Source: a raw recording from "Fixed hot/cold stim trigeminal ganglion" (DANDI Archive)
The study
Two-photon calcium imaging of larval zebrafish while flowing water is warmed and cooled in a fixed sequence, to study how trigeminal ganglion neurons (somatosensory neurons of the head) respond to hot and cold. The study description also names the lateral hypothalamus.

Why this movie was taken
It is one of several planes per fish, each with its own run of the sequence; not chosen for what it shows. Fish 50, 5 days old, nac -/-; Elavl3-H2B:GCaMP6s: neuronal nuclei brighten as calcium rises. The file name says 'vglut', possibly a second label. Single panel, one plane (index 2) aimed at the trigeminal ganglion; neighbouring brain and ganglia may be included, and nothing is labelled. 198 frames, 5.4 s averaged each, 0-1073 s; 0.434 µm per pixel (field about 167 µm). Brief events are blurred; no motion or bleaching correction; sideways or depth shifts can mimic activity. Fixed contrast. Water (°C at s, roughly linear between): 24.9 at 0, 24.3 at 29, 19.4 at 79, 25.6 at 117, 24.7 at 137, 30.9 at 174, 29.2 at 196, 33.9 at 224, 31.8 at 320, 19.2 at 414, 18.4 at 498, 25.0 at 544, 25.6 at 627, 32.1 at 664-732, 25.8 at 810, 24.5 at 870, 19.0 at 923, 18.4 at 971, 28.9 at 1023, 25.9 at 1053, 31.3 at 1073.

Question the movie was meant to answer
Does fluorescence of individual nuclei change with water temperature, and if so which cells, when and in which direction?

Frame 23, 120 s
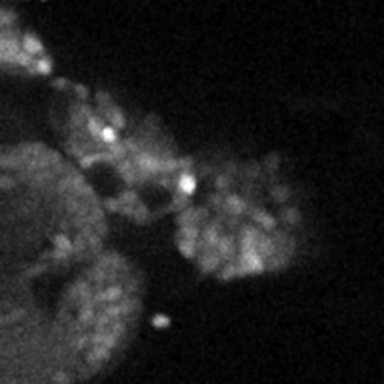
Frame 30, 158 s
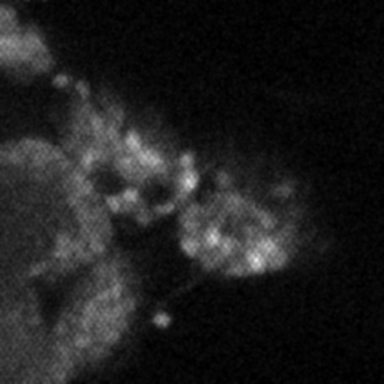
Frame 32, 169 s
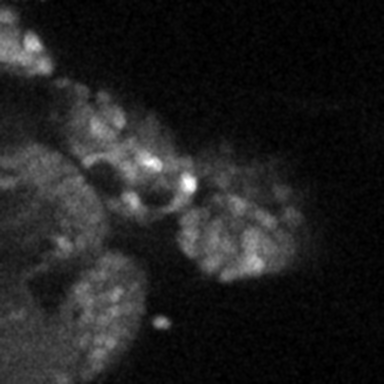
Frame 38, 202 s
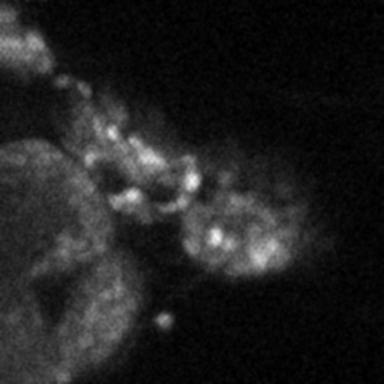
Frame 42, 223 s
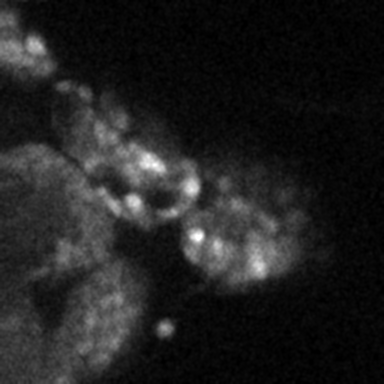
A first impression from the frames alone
A middle inner-group site looks warm-responsive when frames of similar tissue depth are compared. The notes dismissed this site because the tissue moves with temperature, but the sheets allow a rough depth control. One tissue state has the thin process gone, the isolated nucleus bright and the two dark spaces wide open. In that state the site is dim near 25 °C (120, 545, 550, 577 s) and clearly bright in warmer water (169, 180, 245, 664, 670 s; about 30-33 °C). In the state with the process faintly visible, it is weaker at 153, 632 and 643 s than at 272-332 and 719-763 s. It is dim from 392 to 528 s and 822 to 980 s in mild or cold water, and bright again at 1040-1073 s. The nucleus beside the lateral cluster stays bright in the first state at both 25 °C and above 30 °C, so it does not show this pattern. A general effect of temperature on the indicator should not pick out a few nuclei. This weakens the summary's statement that no cell follows heating reliably. All brightness was judged by eye, and a small depth mismatch or an exchange between touching nuclei remains possible. That this is heat-driven firing is inference.

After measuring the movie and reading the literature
A few head-ganglion cells brighten as water warms
In one young zebrafish, about three of 59 nerve-cell nuclei in view grew brighter in at least three of four water warmings, roughly doubling in the two long ones, even when only images of similar tissue depth were compared; the same test found none in two other fish.

What cannot be run comes first: there is no z-stack, calcium-insensitive label, channel block or non-thermal control, and two other fish gave no matching cells (0 of 89 and 0 of 87 peaks, with looser depth matching). The claim is therefore about one fish.

In that fish the first reader was right. The tissue moves with temperature (shift r=-0.86 vertically), and a nucleus drifting into focus could imitate a response. But similar depths recur at different temperatures, so warm frames can be paired with cool frames showing the same surroundings. With partners at 24-26 °C, 54 of 54 matched frames at 30 °C or above were brighter at the site, 1.92 times on average and at least 1.39. The bright nucleus beside the lateral cluster was 1.01 times and the cluster itself 1.04. Matching on the inner group without the responsive sites gave 1.98. In the closest pair the views look alike apart from a few nuclei.

The site rose in 4 of 4 heating episodes: 1.52, 2.04, 1.88 and 1.44. Ten cool blocks treated the same way gave 0.90-1.15. The first and last rises are modest, and single cool frames have reached 1.70, so those two rest on block means. Plane 3, a separate run in the same fish, gave 1.80, 2.21, 1.82 and 1.24. Plane 1 gave only 1.03-1.23 while its reference nucleus rose as much or more, and I do not count it.

The response is selective but not unique. Of 59 peaks in the main plane, two rose more than 1.3-fold in all four episodes, one of them this site, and a third in three of four. Another neighbour brightened in the long heatings but was equally bright in cold water. Touching nuclei make the number of cells uncertain.

Averaging 13 raw frames may blend depths, and smoothing may merge neighbours. This could distort amplitude and cell count, but does not easily explain a consistent rise beside a flat reference. Residual local deformation remains possible, and a global depth regression is nearly collinear with temperature.

That the brightening is warmth-driven firing of trigeminal neurons is inference. It would be expected: zebrafish trigeminal neurons respond to noxious heat (PMC12633415), and mouse trigeminal Trpv1 cells detect warming (PMC12222022). The record reports no result, and no source paper was found. The value is a correction to 'no cell follows heating reliably', with a known kind of response rather than a discovery.

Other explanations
1. Movement in depth or sideways. Seen and strongly temperature-linked (shift r=-0.86 and -0.69). A contribution to amplitude is likely, but as sole cause about 10%: matched ratios stay near 1.9, local matching agrees (1.98), the reference nucleus is flat. A local deformation that spares all matched tissue is not excluded.
2. General temperature effect on indicator or optics: about 2%; neighbours change 0-5% and warming picks out about 3 of 59 peaks.
3. More than one touching nucleus contributes: about 50%; two abutting bright spots are visible. Affects the cell count, not the warm dependence.
4. Arousal, movement or flow-related activity that accompanies heating: about 10%; no behaviour or flow control.
5. The cells are in another cranial ganglion: about 30-40%; untested, and compatible with a warm response.

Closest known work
PMC12633415, opened, passages read: nearest in organism. Larval zebrafish trigeminal neurons expressing GCaMP6s from the trpa1b promoter respond to noxious heat (>37 °C), spared without Trpa1b; cites Trpv1 as a heat receptor. Same: trigeminal calcium response to heat. Differs: noxious range, chosen cell type; here about 28-33 °C, pan-neuronal nuclear label.
PMC12222022, opened, passages read: mouse trigeminal imaging; Trpv1-expressing neurons reliably detect warming. Same: a subset codes innocuous warmth. Differs: mouse.
Haesemeyer and colleagues' larval zebrafish heat-circuit work with trigeminal heat-responsive cells: recalled only; the id I tried was not in the collection. If as recalled, it covers the phenomenon.
Left as new: only this depth-matched instance in one fish.

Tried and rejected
Raw correlation with temperature: dominated by moving edges.
First pooled depth embedding: plane 3 disconnected because planes were not aligned; redone.
Cross-plane matching for the main movie: 2.54x at the site, but the reference nucleus also rose 1.51x and the lateral cluster 1.22x, so not used.
Global depth regression: five components explain 89% of temperature variance, so nearly collinear. Partial r for rectified temperature 0.43 against a circular-shift maximum of 0.26; linear 0.34-0.52 depending on lag. A 20 s leaky drive gave 0.71, but the reference nucleus reached 0.31 (0.43 at 40 s), so no time constant is claimed.
Withdrawn from my first draft: that the site rises before the depth drift settles (not tested), and fish 83 candidates as support (failed).
Averaging: 13 raw frames per image can blend depths or hide bursts, and the 1.2 px smoothing can merge touching nuclei. This could inflate or blur single frames and the cell count; it is unlikely to create a same-sign effect in 54 of 54 matched frames beside a flat reference. The movie shows nearly all raw frames (2574 of 2576), one plane, no projection.

